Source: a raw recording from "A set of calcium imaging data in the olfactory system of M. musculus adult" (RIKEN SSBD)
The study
In vivo two-photon GCaMP imaging of sensory neuron cell bodies, their axon terminals in olfactory bulb glomeruli, and mitral/tufted cells, comparing activity during nasal airflow and during odors.

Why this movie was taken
It is one trial of many in a series on mechanosensory (airflow) responses, not chosen for what it shows. It films olfactory sensory neuron cell bodies in the olfactory epithelium of a living mouse; site and use of an odor (identity unknown) are inferred from the folder name 'OE_odor'. GCaMP (variant not recorded) brightens when calcium rises. Artificial sniffing, one cycle per 0.6 s (inferred). Stimulus times are not recorded; odor onset is put at about 49 s, inferred from sampled trials of the series. Both panels show the same 509 x 24 µm strip, 0.66 µm per displayed pixel. Top: fluorescence, fixed contrast. Bottom: dF/F against the 42-47 s mean, blurred: black no change; red, yellow, white increasing rises; blue, cyan falls. Detector offset is not subtracted. There are 282 frames, 0.106 s apart, each the mean of 3 scans, covering 30.0-59.8 s of a 60 s recording. No motion or bleaching correction; airflow may move the tissue.

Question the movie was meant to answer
Does fluorescence in sensory neuron cell bodies change during artificial sniffing or around the presumed odor time, and if so, where and when?

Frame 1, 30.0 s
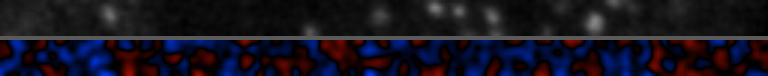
These are olfactory sensory neurons, the bipolar cells that line the nasal cavity. Each sends a dendrite with cilia into the mucus and an axon to a glomerulus in the olfactory bulb. From other work, each mature neuron expresses essentially one odorant receptor. Receptor binding raises cAMP through Golf and adenylyl cyclase III, cyclic nucleotide-gated channels admit calcium and sodium, and a calcium-activated chloride current adds depolarization. Spiking then opens voltage-gated calcium channels in the soma, where GCaMP reports the rise. Some of these neurons also respond to airflow pressure, apparently through the same cAMP cascade, so sniffing alone might activate them. The trial asks whether somatic calcium follows the artificial sniffs, and whether a presumed odor near 49 s recruits particular cells.

At this moment, about 19 s before that time, roughly eight to ten somata stand out from a dim epithelium. Their resting brightness probably reflects differences in GCaMP expression, depth and baseline calcium, so a bright cell is not necessarily an active one. The dF/F map shows only weak, patchy rises and falls that do not match these somata, as expected from noise over dim tissue. No cell shows a clear calcium response yet, though one frame cannot reveal sniff-locked modulation.

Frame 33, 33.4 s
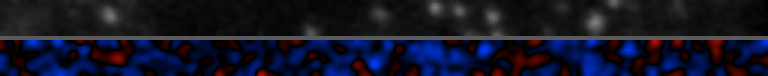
The neurons stay near their resting calcium level through these 3.4 s, with no sustained rise in any soma. The weak dF/F patches are redrawn from one 0.1 s frame to the next and do not build up in a particular cell, as photon noise over dim tissue would. One small soma at the tissue strip's edge brightens by nearly 30% at 32.2 s, but it is back at baseline in the next frame, too brief for a spike-driven GCaMP transient.

Beneath this flicker the tissue does follow the sniffs. Dim tissue swings by about 3% either side of its mean every 0.6 s, and several somata by 5-7%, in each of the five to six cycles. The swing does not accumulate, and some edge cells brighten when most others dim, which points to airflow moving the tissue more than to calcium. Airflow alone is therefore not driving a strong response here. In awake mice some of these neurons do respond to individual breaths (PMC9354957), so few cells in this strip are probably airflow-sensitive, or each sniff evokes too few spikes to see.

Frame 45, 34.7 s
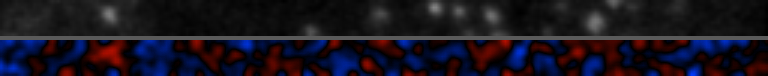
The sensory neurons still show no sustained calcium rise: the same somata keep their resting brightness and none climbs over successive moments. What does change is shared across the tissue and follows the sniffs. Much of the epithelium is dim at 33.4 and 34.0 s, bright at 33.6 and 34.2 s, and dim again by 34.7 s. This continues the 0.6 s swing present since the start, with dim tissue changing by about 3% and responsive-looking somata by 5-8% either side of the mean.

The swing is probably not somatic calcium. It affects dim tissue between cells as well as somata, reverses within about 0.2 s, and runs in the opposite direction in a few cells, including the isolated soma and an edge soma near the central group. All cells keep either the same or exactly the opposite timing, as expected if airflow moves cells at different depths into or out of focus; calcium should lag and should not darken neighbours. The image also shifts by roughly 0.2 µm in step with it. A fluctuation in laser or detector would move every cell the same way. A small calcium signal exactly in step with the movement could still be hidden.

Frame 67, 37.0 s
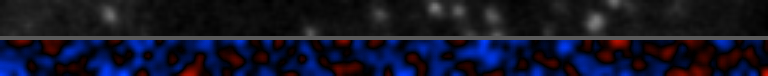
The sensory neurons remain at their resting calcium level: every soma visible at 34.7 s is still there at 37.0 s with nearly the same brightness, and none climbs over successive moments. One faint soma near the strip's edge brightens by about 30% at 35.4 s but falls by half in the next frame and is gone by 35.8 s. A spike-driven GCaMP transient would usually outlast that, so noise is likelier.

The sniff-locked swing continues at the same rate and size. Dim tissue and most somata are bright at 35.4 s and dim at 35.8 and 37.0 s, while at 36.6 s they are midway between a dim and a bright phase. The isolated soma and two edge cells again move opposite to the rest, which keeps airflow-driven movement the better explanation. Roughly four more presumed sniffs have recruited no visible somatic response, though weak activation of individual cells could still be hidden.

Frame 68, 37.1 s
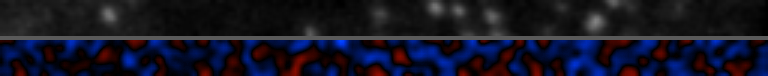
The sensory neurons do not visibly change their calcium in this 0.1 s step: the same somata keep nearly the same brightness and position, and none starts a clear rise.

The weak dF/F pattern is redrawn completely within this single frame, while the average brightness of the tissue does not change. Somatic GCaMP usually decays over several tenths of a second or longer, so falls and rises this brief and scattered are probably photon noise, amplified by dividing by a dim baseline. The tissue as a whole is equally dim in both frames, by about 5%. That fits the trough of the sniff-locked movement, which lasts longer than one frame.

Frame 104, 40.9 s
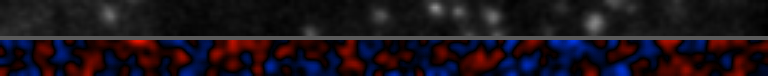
The sensory neurons hold their resting calcium level through another six or so presumed sniffs, and no soma starts a sustained rise. What changes is shared and sniff-locked: dim tissue swings by about 3-4% and most somata by 3-7% either side of the mean in every 0.6 s cycle, with no growth from cycle to cycle. The isolated soma and two edge cells still swing the opposite way, so spiking in particular neurons is an unlikely cause.

Looked at only every 0.64 s, the epithelium seems dim at 37.1, 37.7 and 38.4 s and then brighter from 39.0 to 40.9 s. Each of those moments falls slightly later in the sniff cycle, so a fast movement looks like a slow brightening. Averaged over whole cycles, the tissue brightness stays within about 1%, which leaves little room for slow drift or a slow rise in calcium. Airflow therefore still evokes no visible response in individual cells, although small ones could be hidden.

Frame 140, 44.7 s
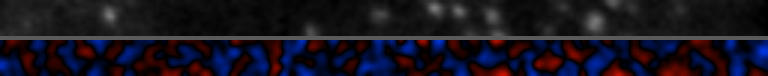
The sensory neurons stay at resting calcium through about six more presumed sniffs: the same somata persist and none climbs over successive moments. No soma rises above the single-frame flicker for more than a moment, including the cells of the central group around 44.1 s.

The sniff-locked swing continues unchanged, at 0.6 s per cycle and about 3% in dim tissue, with the isolated soma and two edge cells still opposite to the rest. Its constant rate and size mean that the airflow cycle and the tissue's movement have not altered. The movement neither builds up nor recruits a cell, so about two dozen presumed sniffs since 30 s have left somatic calcium where it was.

From 42 s these moments help define the dF/F baseline, so the map must average near zero through 47 s. Steady airflow-driven activity would be absorbed into that baseline, but the stable somatic brightness since 30 s argues against a newly developing response.

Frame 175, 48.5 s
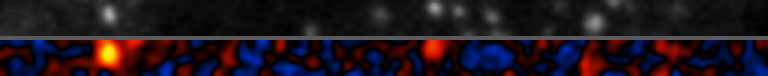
Sensory neurons now raise their somatic calcium, the first change in this trial that clearly exceeds the flicker. All were at baseline through 48.1 s. The isolated bright soma near one end of the strip leads, up by about a third at 48.35 s and 70% by 48.5 s. Its faint neighbour at the strip's edge is also up by more than a third. One soma in the central group rises about a quarter in the last frame, while its neighbours stay near baseline. The large soma farther along is up about 10%, too little to separate from its movement swing. Tissue movement or a shared light fluctuation would not pick out these cells or reach this size.

Onset within about 0.1 s in separated cells suggests a common stimulus, probably odor arriving slightly before the estimated 49 s and opening transduction channels only in neurons with matching receptors. In three other trials of this field the same cells rise at the same moment, so coincident spontaneous firing is very unlikely. A change in airflow remains possible. Whether the rise lasts is not yet known.

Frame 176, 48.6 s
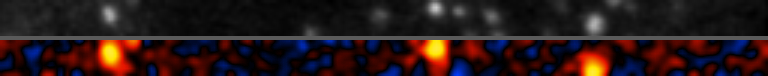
The response is now growing and recruiting: the large soma joins the isolated soma, its faint neighbour and the central soma. The isolated soma stays near 70% above baseline, the faint neighbour reaches almost 60%, and the central soma climbs within 0.1 s from about 27% to 71%. The large soma jumps from about 11% to 41%, beyond the roughly 15% its sniff-locked movement produces from trough to peak, although that movement is brightening it at this moment too. Its rise is centred about 1.5 µm from the middle of the resting cell, and so it is in the other trials of this field. A fixed offset suggests an overlapping or tilted soma more than a passing tissue shift. Other somata in the central group remain near baseline, so the response is still selective.

So fast a climb suggests spike bursts opening voltage-gated calcium channels in these somata. The lag of the central and large somata behind the isolated one, about 0.1-0.2 s, recurs in the other trials. It probably reflects differences in receptor sensitivity, odor arrival through the mucus, or the time the cAMP cascade needs to reach spike threshold. A stimulus beginning within one sniff fits well, though airflow pressure cannot be excluded from this trial alone.

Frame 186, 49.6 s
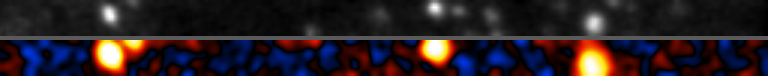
The responding sensory neurons sustain and build their calcium rise instead of firing one brief burst. The isolated soma keeps climbing, from about 150% above baseline at 49.1 s to 180% by 49.6 s. The central soma is fastest to finish, near its maximum of about 145% by 49.2 s; its slight dimming at 49.6 s coincides with the dim phase of tissue movement. The large soma climbs more slowly, to roughly 95%. Its brightness appears to wait and then jump between 49.1 and 49.3 s, but that jump falls on the brightening phase of the sniff-locked movement. Allowing for the movement leaves a nearly smooth climb, also in the other trials.

The faint soma beside the isolated one reaches about 140% and is a fourth responder: tissue at the same distance on the other side hardly brightens, so stray light does not explain it. GCaMP's slow decay would bridge bursts into a smooth rise, so separate inhalations cannot be read from it. Other central somata stay near baseline while the airflow-driven movement keeps its rate and size. That fits receptor-selective odor activation better than the unchanged sniffing that evoked nothing visible earlier.

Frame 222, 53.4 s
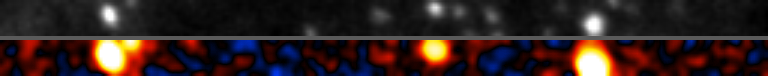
The responding sensory neurons now diverge in their calcium time courses. The isolated and large somata had not peaked at 49.6 s: both climb until about 51.5-52 s, to roughly 220% and 150% above baseline, and are only slightly lower by 53.4 s. The faint neighbour of the isolated soma rises with them to almost 200% and eases to about 160%. The central soma instead falls steadily from its early maximum, to about 110% by 51.5 s and 90% by 53.4 s. The cores of the two strongest cells are partly saturated, but their unsaturated rims show the same rise and early fall.

A response still building 3 s after onset suggests continued odor drive with repeated spiking, since GCaMP decay alone would not readily give it. The central cell's fall probably reflects adaptation: in other work, prolonged cAMP brings calmodulin-dependent feedback on the transduction channels (PMC7198493). A receptor less sensitive to a waning odor would look similar. Differing waveforms and latencies among neurons given one odor are seen elsewhere (PMC9354957). Other central somata stay near baseline. Beside the large soma a very dim spot at the strip's edge rises to about 35%, possibly a weak extra responder or a process. Dim tissue elsewhere brightens by a few percent, greatest near 52 s, perhaps from out-of-focus light.

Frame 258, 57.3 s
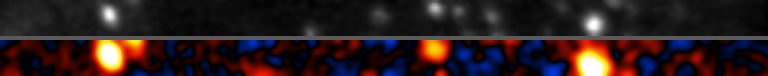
The responding sensory neurons enter a slow, shared decline without returning to baseline. The faint neighbour loses the most, from about 155% to 100% above baseline, roughly half its peak. The rim of the isolated soma, where the signal is not saturated, falls by more than a third from its peak, and the large soma by about a third. The central soma eases from about 87% to 67% by 55.5 s and then stays level; its lower value at 57.3 s lies within the sniff-locked swing.

A fall spread over several seconds is slower than GCaMP decay usually is after firing stops, so these cells probably keep spiking at a waning rate. Transduction-channel adaptation could do this, as could odor thinning in the airstream or clearing slowly from the mucus; without a recorded offset they cannot be separated.

The weak rise beside the large soma stays at about 30-45% throughout. Because it holds while the large soma declines, light from that soma does not readily explain it; a faint edge cell or process is likelier. Other central somata stay near baseline.

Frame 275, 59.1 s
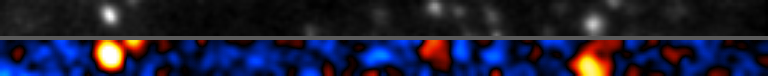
The responding sensory neurons keep their calcium raised until at least 58.7 s, about 10 s after onset, and then much of the epithelium dims together by 59.1 s. Up to 58.7 s the isolated soma, its faint neighbour and the large soma go on declining slowly, while the central soma stays level at about 70% above baseline. That fits continued, slowly waning odor drive.

The last change is not the response switching off. The large soma loses about 30% of its brightness and the central soma 27%, but non-responding central somata lose about as much and dim tissue falls too. The isolated soma and its faint neighbour keep theirs, and two edge somata that usually move opposite to the rest brighten by about 16%. Calcium clearance in the responders would not darken cells that never responded, and a light fluctuation would not brighten others. An unusually large tissue movement through the focal plane is likelier: the dip in dim tissue is about five times deeper than an ordinary sniff-locked trough and comes about 0.2 s before one was due. A real calcium fall in the large soma could be hidden within it, so the trial does not show when the response ends.

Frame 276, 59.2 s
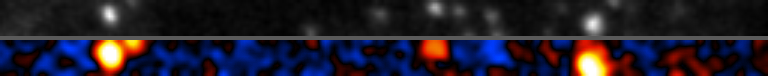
The responding sensory neurons are still at high calcium: the shared dimming at 59.1 s partly reverses within 0.1 s, so it was not the response switching off. The large soma regains more than half of its lost brightness and the central soma about a third, while the isolated soma and its faint neighbour change little. Dim tissue between cells also starts back toward baseline, although parts of the central group remain low. The two edge somata that had brightened begin to dim.

A new spike burst could brighten the responders this fast, but it would not explain the partial recovery of tissue that never responded, still less the opposite change in the edge cells. A brief movement through the focal plane, returning toward its usual position, explains both directions and why the isolated soma was spared. The selective response, probably to odor, therefore persists to at least 59.2 s, over 10 s after onset.

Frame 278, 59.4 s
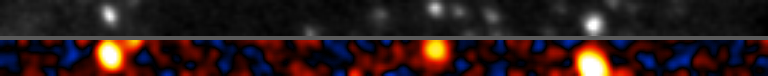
The responding sensory neurons still hold high calcium, and the dip at 59.1 s has now reversed across the epithelium. From 59.2 to 59.3 s the responders change little. By 59.4 s the large and central somata are back at, or slightly above, their level before the dip. In the same step the non-responding central somata and the dim tissue also recover, and the edge somata that had brightened fall below their earlier level.

Because non-responding tissue recovers too, and some cells move the opposite way, this is tissue settling back into the focal plane more than a new spike burst. The dip lasted about half a presumed sniff cycle, but it was much deeper than the regular sniff-locked swing and out of step with it. It is therefore probably an added movement, for example a twitch or breath of the animal, instead of an ordinary sniff. The isolated soma stays steady, and its faint neighbour varies only within its frame-to-frame noise. The cell-selective response, probably to odor, therefore persists to at least 59.4 s.

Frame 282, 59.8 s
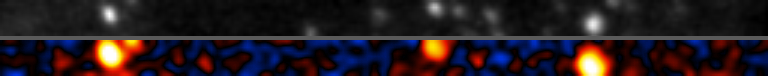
The responding sensory neurons still hold high calcium at the end of the recording, more than 11 s after onset, so the trial never shows recovery. In the last frames the isolated soma stands about 150% above baseline, the large soma about 100%, its level swinging with the sniff, the faint neighbour about 80% and the central soma nearly 60%. The large soma's dimming toward 59.8 s comes with a slight dimming of the whole tissue, on time for the ordinary dim phase of the sniff-locked movement. It therefore says little about calcium.

Across the trial, sniffing alone evoked no sustained somatic response. It did move the tissue: somata swung by a few percent in every 0.6 s cycle, some in the opposite direction to their neighbours, which fits movement and not calcium. From about 48.35 s four neurons responded and a dim edge spot perhaps did so weakly, while their neighbours did not. The same cells rose at the same time in three other trials, which fits receptor-selective odor activation. Prolonged odor drive probably maintains it, but the unrecorded stimulus times leave this inferred.

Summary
Olfactory sensory neurons turn receptor binding into cAMP, open cyclic nucleotide-gated channels, depolarize and spike. Calcium then enters the soma, where GCaMP reports it. From 30.0 to 48.1 s, roughly 30 presumed sniffs, the somata kept their resting calcium. Beneath single-frame noise the tissue swung with every 0.6 s cycle, by about 3% in dim tissue and up to 8% in somata. Some cells brightened as their neighbours dimmed, so this is probably airflow-driven movement through focus.

At 48.35 s the isolated soma rose first with its faint neighbour, followed within about 0.2 s by one central soma and the large soma. Other central somata stayed near baseline, as expected if each neuron's single receptor decides whether it responds. The central soma was near its peak by about 49.2 s, fell, and levelled off after 55 s. The other three climbed until about 51.5-52 s, then declined slowly by a quarter to more than half by 58.7 s. All remained raised at 59.8 s, so continued spiking, probably odor-driven, is likely. Deep dimming at 59.1 s also affected non-responders, spared the isolated soma and reversed, so it was probably an extra tissue movement.

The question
The movie answers it largely. Around the presumed odor time, yes: four somata brighten from 48.35-48.6 s and stay raised to 59.8 s, while neighbours do not, and a dim spot beside the large soma rises weakly. The frames at 48.6, 57.3 and 59.8 s show this against the quiet frames at 30.0 and 37.1 s. Three other trials of the same field show the same cells rising at the same moment. During sniffing alone, fluorescence does change with every cycle, but all cells keep the same or exactly the opposite timing as the dim tissue. That fits movement, and only about 1-2% of fluorescence is left for a signal out of step with it. A small calcium signal exactly in step could be hidden, and activity steady throughout would be absorbed into the baseline. The onset slightly precedes the estimated 49 s, but that estimate is loose. Without recorded stimulus times, odor remains the likely cause. The sniff-locked movement keeps its rhythm and size across the onset, which argues against a change in airflow without excluding it.

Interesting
1. The responders have different time courses: the central soma is near its peak within a second of onset and falls, while the others build for about 3 s. The order repeats in the other trials, so the difference is fairly certain. Receptor sensitivity, adaptation or uneven odor access could cause it. Trials across concentrations, with raw unsaturated traces, would test this.

2. Sniffing changes brightness in every cycle without visible calcium responses, and it can imitate them. The large soma's apparent second step near 49.3 s falls on the brightening phase of the movement and nearly disappears once that is allowed for. I am fairly sure of this, though the correction assumes the swing scales with brightness. Imaging several depths, or adding a calcium-insensitive marker, would separate movement from any true airflow response.

3. Calcium stays high for more than 11 s, longer than GCaMP decay alone would readily allow. Odor lingering in the mucus could prolong it, as could continued delivery. Persistence is clear in all four cells, but its source is unknown. A recorded odor offset, photoionization measurement and longer imaging would separate these.

